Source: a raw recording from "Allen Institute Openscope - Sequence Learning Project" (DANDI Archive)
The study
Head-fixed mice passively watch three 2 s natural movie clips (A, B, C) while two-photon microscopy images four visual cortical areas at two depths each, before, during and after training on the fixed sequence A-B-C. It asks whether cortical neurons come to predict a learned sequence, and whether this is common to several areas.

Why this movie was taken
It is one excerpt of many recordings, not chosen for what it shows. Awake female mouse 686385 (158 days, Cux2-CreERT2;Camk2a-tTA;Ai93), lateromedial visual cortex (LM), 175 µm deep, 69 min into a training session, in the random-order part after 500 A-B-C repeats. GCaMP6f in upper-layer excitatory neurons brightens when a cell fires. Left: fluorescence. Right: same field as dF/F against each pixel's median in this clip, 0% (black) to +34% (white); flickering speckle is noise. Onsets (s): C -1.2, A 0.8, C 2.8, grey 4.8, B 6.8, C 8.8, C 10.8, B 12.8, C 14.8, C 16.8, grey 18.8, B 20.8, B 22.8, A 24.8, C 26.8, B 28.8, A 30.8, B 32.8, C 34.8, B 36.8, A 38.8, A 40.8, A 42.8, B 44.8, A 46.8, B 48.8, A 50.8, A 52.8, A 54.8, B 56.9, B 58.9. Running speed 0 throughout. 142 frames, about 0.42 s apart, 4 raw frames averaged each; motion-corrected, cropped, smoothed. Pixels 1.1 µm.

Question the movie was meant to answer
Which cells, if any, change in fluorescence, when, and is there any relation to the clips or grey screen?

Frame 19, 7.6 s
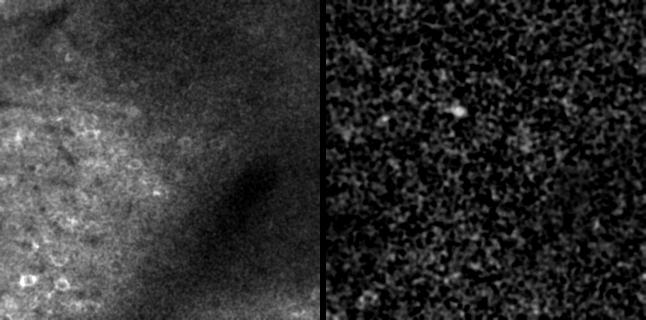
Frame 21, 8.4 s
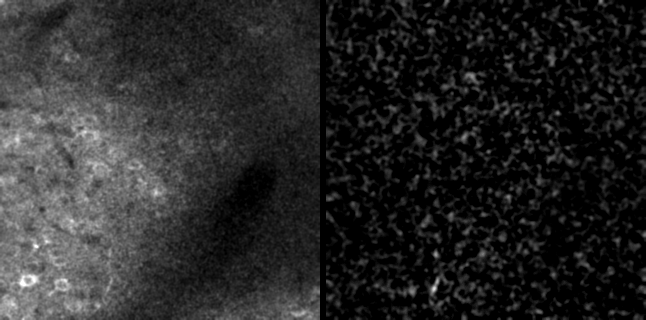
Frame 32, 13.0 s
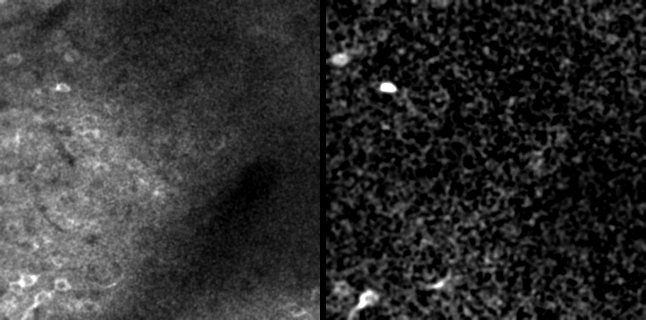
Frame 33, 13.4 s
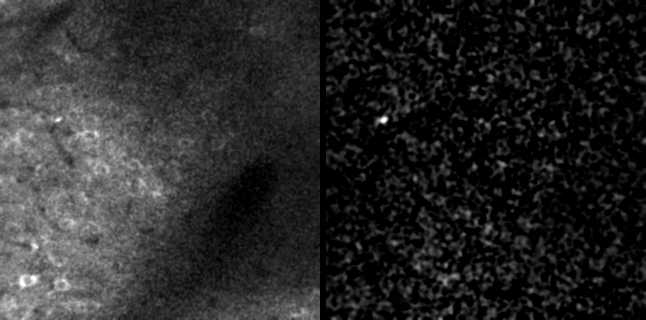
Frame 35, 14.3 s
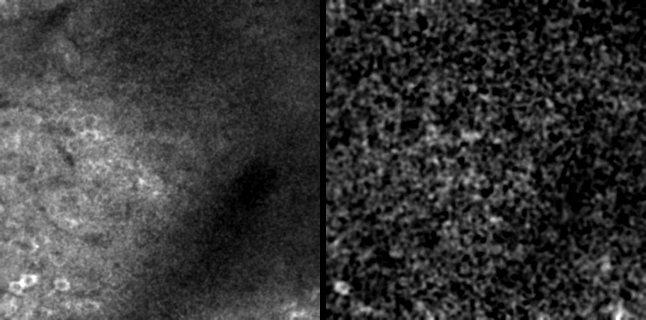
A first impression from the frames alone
B-onset neuron fires when B follows C or grey, never when B follows its trained predecessor A. Sorting the reported B onsets by the preceding stimulus gives a pattern the notes do not mention. After C (12.8, 28.8, 36.8 s) this soma fires clearly twice (47% and 41%) and shows only a weak rise of about 15% once. After grey it fires at 6.8 s (86%) but not at 20.8 s. After A, the trained A-to-B transition (32.8, 44.8, 48.8, 56.9 s), it gives no clear burst in four trials, and none after B (22.8, 58.9 s). A neuron suppressed when B is expected, or released when B is out of order, would look like this. Adaptation by recent input, slow excitability drift and chance fit too: 3 of 7 versus 0 of 4 is weak, and the grouping was made after seeing the data.

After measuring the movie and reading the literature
Cell marks clip B's start, on some trials
In one minute of recording, one mouse visual-cortex neuron fired briefly at the start of movie clip B on 4 of 11 showings (3 of 3 after clip C, 1 of 2 after grey, 0 of 4 after clip A, 0 of 2 after B), too few trials to tell learning, the preceding picture and plain unreliability apart.

The tests that would decide the cause (pre-training session, ordered block, full random block, clip pixels, eye position) are not available here, so what follows settles the observation, not the mechanism.

Seen: a soma with a thick process, almost invisible at rest, lights up at 4 of 11 B onsets, in the first frames after the change. A template of its shape scores 36, 18, 19 and 7 there, and at most 2.5 at 19 onsets of other stimuli; leaving each burst out of its own template changes little, and only 2 of 142 circular shifts, the true one included, match the locking. Split by predecessor, it fires after C 3/3, grey 1/2, B 0/2 and A 0/4. The weak response at 28.8 s is real. The A trials are true misses for ordinary bursts, since a burst added to those frames is recovered at z 17-21, although very faint ones could escape and 56.9 s is borderline. Averaging and saturation cannot make this pattern. Excerpting can: 59 s leaves three or four trials per group.

Untested is why. The C versus A contrast reaches the smallest p that seven trials allow (0.029, one-sided), chosen after the fact. A random 4-of-11 responder misses all four A trials one time in ten. The cell is also silent at 20.8 s after grey and 22.8 s after B, both out of trained order. In 15146, six days later, the registered place lights up in the cell's shape at 1 of 3 B onsets, all after C, so the same transition appears unreliable, with the caution that the cell is dim there. In 15178 it is half out of field.

Other B-onset cells of this mouse, ten entries over two movies with one cell seen twice, fire at 9 of 28 onsets after A and 6 of 24 after C, so they show no shared suppression by A. Evidence against my reading: the target's pooled split stays in the same direction (6/13 versus 0/6, one-sided p 0.063); cell (61,87) leans the same way; and the tracked cell (153,281), although it fires after A in the main clip, totals 4/8 after C and 1/6 after A over three sessions.

I infer a sparse, stochastic onset response, as known for natural movies in V1 (PMC8397750), with dependence on the previous picture (PMC2860500) the leading rival. The nearest experiment, in V1 L2/3, found no order effect (PMC10849505), though unexpected gratings do raise gain (PMC9981605). The record reports nothing on it, and searches found no paper from the dandiset. What is new is only one LM example with an unproven predecessor dependence.

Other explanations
1. Low-level transition effect: A's last frames adapt or mask the cell's feature, or the C-to-B and grey-to-B image change suits it (about 19%). For: the response is in the first averaged frames after the change; the C/A split is clean; two other cells of this mouse lean the same way over few trials. Against: grey-to-B 1 of 2; C-to-B only 1 of 3 in 15146. Needed test, not possible here: clip pixels, and the same transitions before training.

2. Learned suppression of expected B, or release when out of order (about 5%). For: 0 of 4 after A following 500 A-B-C repeats. Against: silent at 20.8 s after grey and 22.8 s after B; the other B-onset cells show 9/28 after A against 6/24 after C. Needed test, not possible here: pre-training session and ordered block.

3. Arousal, gaze or slow excitability drift (about 5%). For: the largest hit is early and all A-to-B trials come after 32 s. Against: the 36.8 s burst follows the first A-to-B miss; running is 0. Pupil and gaze untested.

4. Motion, focus or neighbour contamination (under 1%). Shifts are at most 0.1 px and events have the cell's shape. A thin neurite of the neighbouring ringed soma crosses near the ROI but does not match the template.

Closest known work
Nearest: PMC10849505 (opened, passages read). L2/3 excitatory cells in mouse V1, passive multi-day ABCD training; no significant effect of unexpected order (p = 0.64, n = 123 cells). Same question. Differs: V1 and an unlearned-order test of fixed sequences rather than LM and random-order natural clips.

PMC9981605 (opened, passages): V1 GCaMP6f, unexpected gratings give higher gain, modelled with adaptation plus expectation. Differs: V1, gratings, within-session predictability.

PMC12803279 (opened, passages): V1 global/local oddball; global predictability alters responses and adaptation confounds it. Same confound, different stimulus and area.

PMC8397750 (opened, passages): V1 responses to natural movies are sparse, well timed and stochastic, with gain unstable over weeks. Fits the best explanation; not sorted by preceding clip.

PMC2860500 (opened, passages): the response to an image transition in areas 17/18 depends on the preceding image. Fits the low-level rival; no learned order.

Left as new: only one LM example of a B-onset cell with an unproven dependence on the preceding clip.

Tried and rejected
- All-ROI test: C-to-B 6.2% versus A-to-B 5.2% in the main clip; 8.5% versus 10% in 15178. Other mice: 3 C-to-B-poor tallies with 2 trials each, 4.9% versus 1.2% (15378) and 1.5% versus 4.4% (15208), opposite in sign. No consistent direction.
- Time since last B as the cause: rho 0.0.
- Motion and contamination: rejected.
- 15146 with a plain ROI mean gave z 4.5 at B 36.8 but 5.9 at a non-B time, because the background moves. The spatial template then gave 36.8 s as the only frame above z 2.2. The template was adopted after seeing the first result.
- 15178: only 294 of 536 template pixels are in field; the z 4.3 event at B 52.9 (after B) coincides with striped background and is not convincing by eye.
- Neighbour (28,279) splits the opposite way (A 2/4, C 0/3), but it is partly display-saturated and also fires once at a non-B onset, so it is weak evidence.
- Display, averaging and excerpting: the saturation only caps large bursts. Averaging 4 raw frames (0.42 s) can dilute but not hide an ordinary burst. Excerpting matters: this is 59 s of a 69-min session with only 3-4 trials per predecessor, and it could by itself produce the split.

